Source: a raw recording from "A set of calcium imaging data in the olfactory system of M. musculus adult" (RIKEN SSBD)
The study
The authors use in vivo two-photon GCaMP imaging in adult mice at several stages of the olfactory system (sensory neurons, their axon terminals in glomeruli, mitral/tufted cells) to compare activity during nasal airflow and during odors at several dilutions.

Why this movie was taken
It is one trial of a series with 'Hex' (hexanoic acid or hexanal, 1:100) under periodic or continuous airflow; this one is labelled periodic, one artificial sniff per 0.6 s. Odor, dilution, airflow and the target (mitral/tufted cells, dendrites in glomeruli) are inferred from labels or signals. GCaMP variant not recorded. Both panels show the same 509 x 24 µm strip, 0.66 µm per displayed pixel. Top: fluorescence (gray, brighter when calcium rises). Bottom: dF/F against the mean of 47-52 s, blurred 4 µm: black no change, red +30%, yellow +80%, white +150% or more, blue -25%, cyan -50%. 207 frames, 0.106 s apart, each the mean of 3 scans, cover 47.0-68.8 s of a 76 s recording. Odor onset, about 54 s, is only inferred from other sampled trials; its end is unknown. No motion or bleaching correction, so movement or focus drift can also change dF/F. The trial was not chosen for what it shows.

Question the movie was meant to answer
Does calcium signal in the strip change with the sniff cycle or around the odor period, and if so where, when and in which direction?

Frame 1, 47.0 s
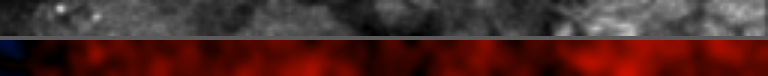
The strip probably crosses several glomeruli of the olfactory bulb, where mitral and tufted cells spread their apical dendritic tufts. Patches of GCaMP-bearing neuropil tens of micrometres wide, separated by darker gaps, fit tufts divided by cell bodies, vessels or poorly labelled tissue. The two bright spots near the dim end could be small somata or dendrites cut in cross-section.

In the mouse bulb, sensory axons carrying one receptor type converge on a glomerulus and release glutamate onto these tufts, while periglomerular and granule interneurons inhibit the mitral and tufted cells. Because many sensory neurons also respond to air pressure, airflow alone can drive calcium in rhythm with sniffing. The experiment asks how an odor, here 'Hex', adds to, replaces or suppresses that drive.

No odor is expected yet. Calcium is modestly above its own pre-odor average in most of the strip, by roughly 10–30%, and most strongly in the bright neuropil at the end away from the spots; the far dim end is slightly below average. So broad a rise suggests many glomeruli caught together in an active sniff phase, but one frame cannot separate that from a slow decline across the baseline, bleaching or a small focus shift.

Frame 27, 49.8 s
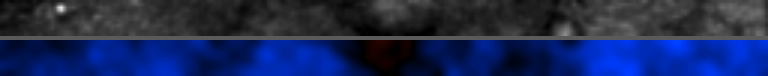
The tufts are swinging calcium up and down together, about once every 0.6 s, rather than drifting. In the bright neuropil, highs of roughly 15–18% above the pre-odor mean come at 47.5, 48.2, 48.8 and 49.3 s, separated by lows of 15–20% below at 47.3, 48.0, 48.6, 49.1 and 49.8 s. Such regular returns rule out bleaching or a one-way decline as the main cause of the earlier high signal.

The spacing matches the artificial sniff, as expected if each air pulse excites sensory axons, whose glutamate drives the tufts. Companion trials of the same strip under continuous airflow lack this rhythm, so the air pulses probably set it rather than breathing or heartbeat. The central patch and far dim end look out of step: the patch stays close to its mean as the bright neuropil bottoms at 48.0 and 49.8 s. Glomeruli are known to differ in sniff phase, probably through input timing and local inhibition. Such offsets also argue against uniform brightness flicker.

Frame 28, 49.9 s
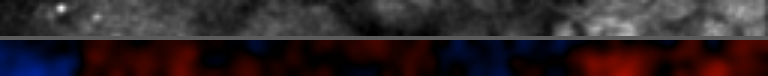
Most tufts turn from trough to rise within one 0.1 s frame: the bright neuropil climbs from about 20% below its pre-odor mean to about 7% above, with small parts near 20%. The turn falls at the same point of the 0.6 s airflow cycle as the earlier rises. Before any expected odor, this fits a volley of air-driven sensory input depolarizing mitral and tufted dendrites, with calcium probably entering through glutamate receptors and voltage-gated channels.

The dim end stays below its mean and the central patch hardly changes, so the tissue is not rising uniformly; timing or strength of input may differ between glomeruli.

The rise is fast, but a quick GCaMP variant could follow it. The brighter small spot holds its place and brightness, so in-plane movement is unlikely to cause the swing; the fainter spot reappears with the tufts beside it.

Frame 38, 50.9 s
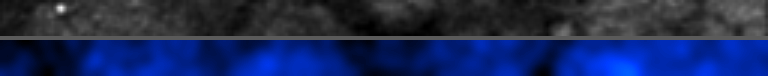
The mitral/tufted dendrites complete about two calcium cycles, with highs around 49.9–50.1 and 50.5–50.6 s and lows around 50.3–50.4 and 50.9 s. That spacing again matches the 0.6 s airflow cycle. The bright neuropil climbs from about 15% below its mean to roughly 15% above within 0.2 s, then sinks over about 0.4 s to nearly 20% below. A quick rise and slower fall fits a brief volley from sensory axons, followed by calcium clearance and probably feedback inhibition.

The dim end lags: it peaks later, stays above its mean at 50.2 s as most neuropil dips, and falls less by 50.9 s. The central patch, which barely changed in the last frame, does dip at 50.4 s, so it is delayed or weakly driven rather than silent. Such lags suggest different sniff phases across glomeruli.

The fainter spot fades at each low while the tissue outline and the brighter spot hold, so it is probably a rhythmically active soma or dendrite, though a very local focus change remains possible.

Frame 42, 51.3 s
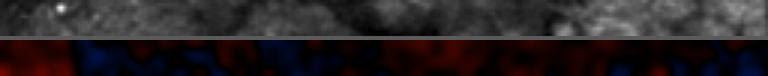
The mitral/tufted dendrites run through another air-driven cycle before any expected odor, and the order in which regions join it repeats. Bright neuropil and the tuft patch beside the fainter spot start climbing at 51.0 s and peak near 51.1 s, roughly 10–20% above their means. At 51.0 s the far dim end is still sinking, and the dim stretch between the central patch and the bright neuropil remains lowest; both peak about 0.1 s later.

By 51.3 s the leading tufts are back near their means while the far end stays elevated, with an abrupt border against the neighbouring patch. That border fits adjacent glomeruli, or neuropil compartments, with different sniff phases, probably set by sensory input timing and local inhibition. A uniform focus shift would not easily produce it.

The fainter spot brightens and fades with its neighbouring patch while the brighter one stays nearly steady, which favours an active soma or dendrite, though local movement remains possible.

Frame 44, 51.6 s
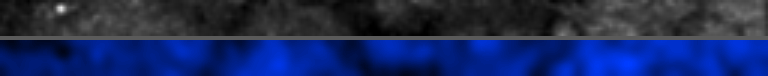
The mitral/tufted dendrites have reached the trough of another airflow cycle, about 0.6–0.7 s after the last one and still before the expected odor. The earliest tufts to peak also lead the fall: by 51.4 s the bright neuropil and the tuft patches toward the dim end are already below their means, while the far end and the stretch before the bright neuropil are closer to theirs. By 51.6 s nearly all the neuropil is roughly 10–25% low, and the sharp border at the far end has gone. That border therefore marked a difference in timing, with neighbouring compartments sharing one sniff rhythm. Calcium is probably being cleared as sensory drive wanes, perhaps helped by inhibition.

The central patch now falls about as far as its neighbours, so delay explains it better than weak drive.

The brighter spot stays near its own mean while the surrounding tufts dim, which argues against a uniform brightness loss, although the quick drop could still include some tissue movement.

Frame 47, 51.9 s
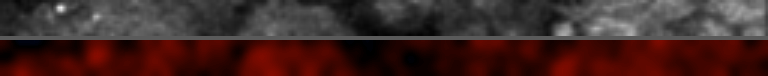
A new air-driven volley reaches the mitral/tufted dendrites, about 0.6 s after the last and still before the expected odor, and the same tufts lead. Between 51.6 and 51.7 s, the tufts beside the fainter spot and the bright neuropil jump from roughly 15–25% below their means to about 10–15% above. The far dim end and the stretch between the central patch and the bright neuropil are still below theirs, and follow by 51.8–51.9 s, as the leaders pass their peak and ease back.

Leaders lie on both sides of this lagging stretch, so calcium is not sweeping along the tissue as a wave. Each compartment probably follows the timing of its own sensory axons, shaped by local inhibition.

The central patch only reaches about its mean by 51.9 s. Delay alone may therefore not explain it, and weaker drive or stronger inhibition returns as a possibility. The fainter spot again returns with its neighbouring tuft, while the brighter one barely changes.

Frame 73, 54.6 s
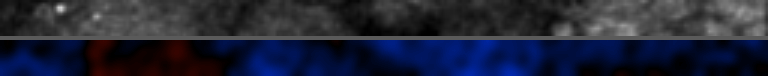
The mitral/tufted dendrites keep following the air pulses across the expected odor onset near 54 s, with no clear odor response yet. Highs near 52.3, 52.9, 53.6 and 54.2 s and lows near 52.7, 53.3, 53.9 and 54.5 s fit the 0.6 s rhythm. Bright neuropil reaches about 15–25% above its pre-odor mean at 52.3 s, before any expected odor, so the smaller high of about 12% at 54.2 s lies within the spread of air-driven volleys.

The phase order also survives. At 53.2 s the leading tufts are already well below their means while the far dim end and central patch stay near theirs. At 54.6 s the tufts beside the fainter spot are already slightly above theirs while most others remain low, probably the start of the next volley rather than an odor-selective glomerulus.

The central patch only reaches about its mean at 53.7 and 54.2 s as its neighbours rise, favouring weak drive or local inhibition, with a delay of about 0.1 s adding to the difference.

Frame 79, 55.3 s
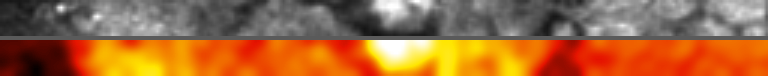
The first strong odor-like response arrives: mitral/tufted dendrites across most of the strip load far more calcium than in any earlier air-driven cycle. One ordinary volley peaks at 54.7 s and falls to a trough at 55.0 s. By 55.1 s the central patch is already about 80% above its pre-odor mean, and by 55.3 s it reaches 150% or more, while most other tufts stand at roughly 40–80%.

The order has changed too. The tufts beside the fainter spot, usually leaders, are still near or below their means at 55.1 s and surge only by 55.3 s, roughly on the airflow schedule. The central patch, which I thought weakly driven, leads, so its weak response was to air rather than a general inability to respond. It probably belongs to a glomerulus whose receptor is sensitive to 'Hex', with others recruited at this high concentration.

The far dim end barely rises, and the tissue outline holds, so movement cannot explain most of this.

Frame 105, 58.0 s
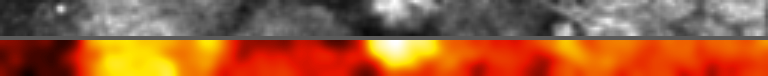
The mitral/tufted dendrites now separate into compartments with different odor time courses. The central patch stays near or above 150% in its brightest part through 56.2 s; from 56.3 s it dips to roughly 90–100% on average at each airflow low and recovers at each high. The tufts beside the fainter spot build in steps, from roughly 60% at 55.7 s to about 115–125% by 56.0–56.4 s. Their roughly 100 µm territory has sharp, stable borders, as expected for one glomerulus whose dendrites share receptor input. Its later build-up may reflect lower odor sensitivity, slower sensory recruitment or local excitation.

Most other tufts swing between about 20–40% and 50–80%, so each sniff still modulates a raised calcium level. From about 56.4 s the slow glomerulus falls out of step with them: it peaks near 56.4, 57.0 and 57.6 s, at or just after their lows, and dips to about 80% near 57.4 s and 70% at 58.0 s. Its drop at 58.0 s is therefore largely sniff phase on a slowly declining level.

At the edge of the bright neuropil a small focus gains calcium step by step, to about 85% at 57.9 s, perhaps a cell recruited gradually by repeated odor volleys. The far dim end rises by about 20–25% at the first highs, then falls to only a few percent above its mean by 57.6 s: weak drive, perhaps with lateral inhibition.

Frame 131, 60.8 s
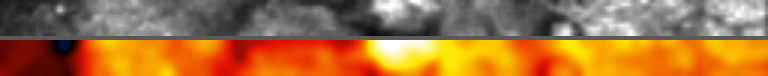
The mitral/tufted dendrites keep responding to odor and air together, and the slow glomerulus beside the fainter spot stays clearly out of step, peaking about 0.3–0.4 s after its neighbours. As most other tufts sink to about 20–30% above their pre-odor means at 59.4 s, it brightens to roughly 90%, then drops to about 45% at 59.7 s. Opposite changes across a sharp border, with the outline holding, argue against shared movement. Since this glomerulus led the air-driven cycles, odor has probably shifted when in the sniff it is driven, through later sensory recruitment or rebalanced inhibition. In companion trials with continuous airflow, where the odor itself appears pulsed, it lags by a similar amount, so the delay seems to belong to the odor input rather than to air pressure.

Its calcium also declines from sniff to sniff: highs fall from just over 100% at 58.2 s to about 80% at 60.6 s, and lows from about 70% to 40–45%, perhaps adaptation.

The central patch swings between roughly 70–110% and 130% or more throughout, so its dips are sniff-locked rather than lasting decay. The far dim end stays near or slightly above its mean, with only brief local dips below.

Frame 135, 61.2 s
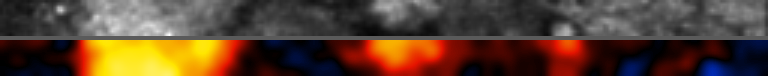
The slow glomerulus beside the fainter spot and the other mitral/tufted dendrites again move in opposite directions within one airflow cycle. Its calcium bottoms at about 40–45% above its pre-odor mean near 60.9–61.0 s, then climbs to roughly 80–90% by 61.2 s, while most tufts fall from about 60% to their means or slightly below, chiefly after 61.0 s. The same opposition appeared at 59.4 s, three airflow cycles earlier, so the odor-period phase shift is locked to the airflow. Stable borders and tissue outline argue against movement.

This trough is deeper than the 15–30% at 59.4 s, although the preceding high was still strong. The raised calcium level between volleys therefore seems to be fading while rhythmic drive persists, perhaps through sensory adaptation, stronger inhibition or waning odor; one trough cannot decide. The central patch drops from 150% or more to about 60%, so even this strongest responder is heavily sniff-modulated.

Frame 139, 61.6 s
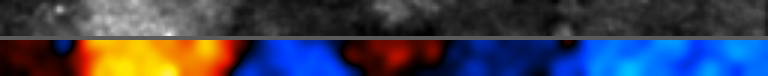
The air-driven mitral/tufted dendrites miss their next calcium rise. Most tufts were near their trough at 61.2 s and should have been climbing by 61.3–61.4 s, but calcium keeps sinking. The bright neuropil falls from about its pre-odor mean to roughly 30–35% below, faster at first and then more slowly, and ends lower than the 15–20% of the pre-odor troughs.

The air pulse itself probably arrived. The far dim end rises to about 10% above its mean at 61.5 s, on its usual slightly late schedule, and the slow glomerulus dips to about 60% at 61.5 s and turns up again by 61.6 s, where its out-of-step rhythm would put it. Most tufts therefore seem unable to respond to this volley, which fits inhibition at odor offset, sensory adaptation, or both. Loss of air drive alone is a poor explanation: in companion trials with continuous airflow these tufts had no air-driven rhythm to lose, yet they fall as fast after odor.

Release is uneven. The slow glomerulus stays well above its mean, without its deep trough of 60.9–61.0 s, and the central patch falls to about 15%. The held outline of the tissue argues against focus loss.

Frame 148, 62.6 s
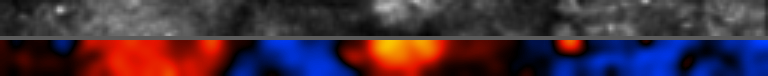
The airflow-locked calcium rhythm returns, but most mitral/tufted dendrites now ride on a depressed level. Calcium bottoms near 61.7–61.8 s, climbs to a high near 62.0 s, sinks, and rises again at 62.6 s. These highs are 0.6 s apart and fit the earlier schedule, so the skipped rise near 61.4 s was one volley the tufts failed to follow, not lasting loss of airflow.

The bright neuropil swings only between about 38% and 12–20% below its pre-odor mean, so its peaks stay under baseline. With air drive back, post-odor inhibition or sensory adaptation explains the suppression better than lost input alone, though weaker pulses remain possible.

The central patch climbs from about its mean to roughly 70% in 0.2 s, falls to about 20% by 62.5 s, then regains about 55%. This far exceeds its pre-odor volleys. In companion trials with continuous airflow it shows no such rises after odor, so the air pulses seem to be needed; a heightened response to them fits better than a steady odor residue, though odor carried in each pulse remains possible. The slow glomerulus falls as others rise, from about 70% to 35%, rebounds to about 50% at 62.4 s, then slips to about 25%, keeping its opposite phase while its odor response wanes.

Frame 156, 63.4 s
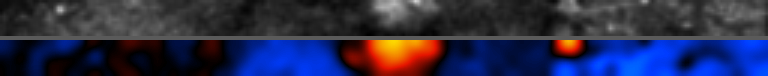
The mitral/tufted dendrites complete another airflow cycle while the odor response drains away from one glomerulus and its after-effect persists in another. The slow glomerulus dips at 62.7 s, recovers to about 25–35% above its pre-odor mean by 63.0 s as the others reach their trough, then falls to about its mean by 63.3 s as they rise. It keeps its opposite phase, but its raised calcium has largely gone, at least for this part of the sniff.

The central patch peaks near 80% at 62.7 and 70% at 63.3 s, reaching 90–100% in its brightest part, and falls to about 25% between. Altered excitability, or odor still carried in each air pulse, could keep it responding so strongly.

The bright neuropil stays at or below its mean overall, at about 33% low at 63.0 s. At its edge, the small focus that gained calcium during the odor again swings between about 20% and 75% above, in step with the central patch, and a few smaller puncta stand out nearby. In a repeat trial of the same strip these structures start dim and emerge again with odor, so activity explains them better than a change of focus. The focus may be a soma or dendrite with its own odor-driven input, escaping its neighbours' suppression.

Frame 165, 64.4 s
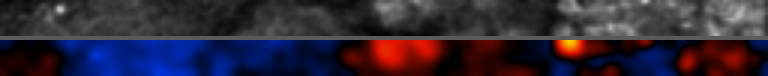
The mitral/tufted dendrites are coming out of their post-odor depression, while the odor after-effects decline unevenly. The bright neuropil still sinks to about 30% below its pre-odor mean at 63.6 and 64.2 s, a little less than the 33–38% of the previous lows, and its highs climb to about its mean at 63.9 s and slightly above at 64.4 s. Peaks rising faster than troughs suggest that each air volley is regaining strength, probably as sensory axons recover from adaptation or inhibition relaxes; one high is not full recovery.

The slow glomerulus loses its last raised calcium: at its neighbours' troughs it goes from about its mean to 10% below, reaching 14% below at 64.4 s. It now shares the depression, later than the others.

The central patch peaks near 60% at 63.9 s, below its two previous highs, and bottoms near 10% at 64.2–64.3 s, so its response is waning. The focus at the edge of the bright neuropil still reaches about 80%, which supports a separately driven element rather than spillover from shared activity.

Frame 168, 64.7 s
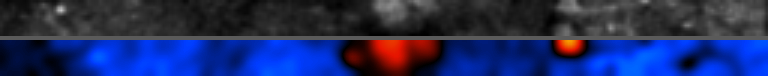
The mitral/tufted dendrites complete another air-driven cycle, and the odor-sensitive central patch still responds well above its neighbours. Its calcium climbs from about 27% above its pre-odor mean at 64.4 s to roughly 60% at 64.5 s, then falls to about 23% by 64.7 s. That high only matches the one at 63.9 s, so its decline pauses for a cycle rather than reverses. Lasting excitability, or odor still carried in each pulse, could sustain it.

The bright neuropil holds patches slightly above its mean through 64.5 s, then drops to about 20% below by 64.7 s. Its peaks are recovering, but calcium between volleys remains depressed, probably through inhibition or weakened sensory drive.

The slow glomerulus stays about 15–20% low and barely follows the cycle. Its opposite-phase rise is missing as the tufts between it and the central patch fall, which ties that rhythm to the odor response. The edge focus declines only to about 55% in its brightest part, again resisting its neighbours' fall.

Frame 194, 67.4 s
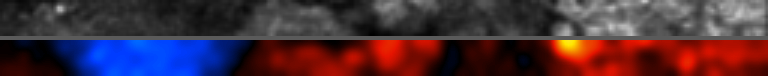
The mitral/tufted dendrites are recovering their air-driven rhythm everywhere except the slow glomerulus, which has gone almost silent. The bright neuropil now peaks about 20–30% above its pre-odor mean at 65.6 and 67.4 s, close to its earlier air-driven highs, with shallower lows at 66.5 s. The tufts between the slow glomerulus and the central patch also rise above their mean. The slow glomerulus stays about 20–35% low whatever the airflow phase, behind stable borders, although it led these volleys before odor. Tissue-wide inhibition or focus loss would not single it out. Its own sensory axons are probably adapted or releasing less glutamate, perhaps with inhibition within the glomerulus.

The central patch is now waning: at matching airflow phases it falls from about 40% above its mean at 64.7 s to 15% at 66.5 s, and from 50% at 65.6 s to 35% at 67.4 s. The edge focus still returns to about 75–80%, so its raised calcium outlasts that patch's response.

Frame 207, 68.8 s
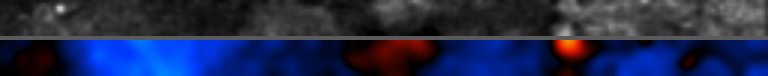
By the end of the clip the mitral/tufted dendrites have largely regained their pre-odor rhythm. The bright neuropil peaks about 20–25% above its pre-odor mean at 67.4, 68.0 and 68.6 s, one airflow cycle apart, with lows near 15–20% below, so the depression between volleys has mostly lifted too.

The slow glomerulus has not recovered. It stays about 20–30% low, with only a shallow ripple in step with the others, perhaps weak residual drive or light from neighbouring neuropil. Its sharp border returns as the adjoining tufts rise at 68.6 s. Lasting adaptation of its own sensory axons, or inhibition confined to it, remains the likeliest cause.

The central patch still rises to about 20–30% at each high, with little further decline, and is raised at 68.2 s as the others fall, so it lags by about 0.1 s.

The edge focus cycles between about 50% and 80% without declining. Its emergence with odor in a repeat trial makes a chance focus shift unlikely. Under continuous airflow it falls back to or below its mean after odor, so it probably now responds more strongly to each air pulse, through lasting excitability or altered inhibition, rather than to remaining odor alone.

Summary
In the olfactory bulb, sensory axons carrying one receptor type drive the mitral/tufted dendrites of one glomerulus, while local interneurons inhibit them. The strip probably crosses several glomeruli. Before odor (47.0–55.0 s), air pulses drove calcium up and down every 0.6 s, roughly 15–20% either side of the mean in the most strongly driven neuropil and less elsewhere, with some compartments lagging by up to 0.1 s. At 55.1–55.3 s a much larger response arrived: the central patch led and reached 150% in its brightest part, and most other tufts reached 40–80%. The slow glomerulus beside the fainter spot built to about 125% by 56.4 s and from then on peaked about 0.3–0.4 s after its neighbours. Ten odor-period volleys later, from 61.2 to 61.6 s, most tufts fell below baseline and skipped one rise, although the far end and slow glomerulus suggest that the air pulse still arrived. The rhythm returned by 62.0 s on a depressed level. Most tufts had largely recovered by 67.4–68.6 s; the slow glomerulus stayed 20–30% low, while the central patch and a small edge focus remained raised.

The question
Yes to both parts, though causes remain partly open. Calcium follows the sniff cycle in nearly the whole strip: pre-odor highs (49.9, 50.6, 51.1 s) and lows (50.4, 50.9, 51.6 s) fit the 0.6 s airflow, with regional lags. Companion trials of the same strip under continuous airflow are flat before odor, which ties this rhythm to the air pulses. Around the odor period calcium rises from 55.1 s, most in the central patch and slow glomerulus and least at the far dim end, then falls below baseline in most tufts after 61.2 s. The rise, the fall and the skipped beat recur in a repeat trial, and continuous-airflow trials show a similar rise and fall. Stable borders and a tissue outline that holds to about a micrometre argue against movement. Without recorded odor times or an odor-free trial, the movie cannot prove that 'Hex' itself caused these changes or separate inhibition from adapted input.

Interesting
1. The slow glomerulus led the air-driven cycles, then from 56.4 s ran nearly opposite to its neighbours, still visible at 61.2 and 63.0 s. It lags similarly when odor comes in continuous airflow, so odor input probably sets the delay. The shift is clear; whether it begins in sensory axons or local circuits is a guess. Imaging sensory terminals in the same glomerulus across dilutions would test this.

2. That glomerulus was strongly excited, then stayed low with little rhythm from 64.4 to 68.8 s while its neighbours recovered. I am fairly sure of the selective loss, unsure of the mechanism. After 30 s of odor, glomerular habituation in mice was traced to reduced peripheral input (PMC4585128); this exposure appears to last only about 6 s, so presynaptic or intraglomerular inhibition remains possible. Glutamate imaging there, longer recordings and GABA-receptor block would help separate them.

3. After odor, the central patch and the edge focus respond to air pulses far more than before; the focus still cycles between about 50% and 80% at the end. Both fall to or below baseline under continuous airflow, so the pulses seem to be needed. Odor may leave these elements more excitable, or each pulse may still carry odor. The focus returns in a repeat trial, which makes a chance focus shift unlikely. Odor-free pulses through a clean line, with a structural second channel, would decide.

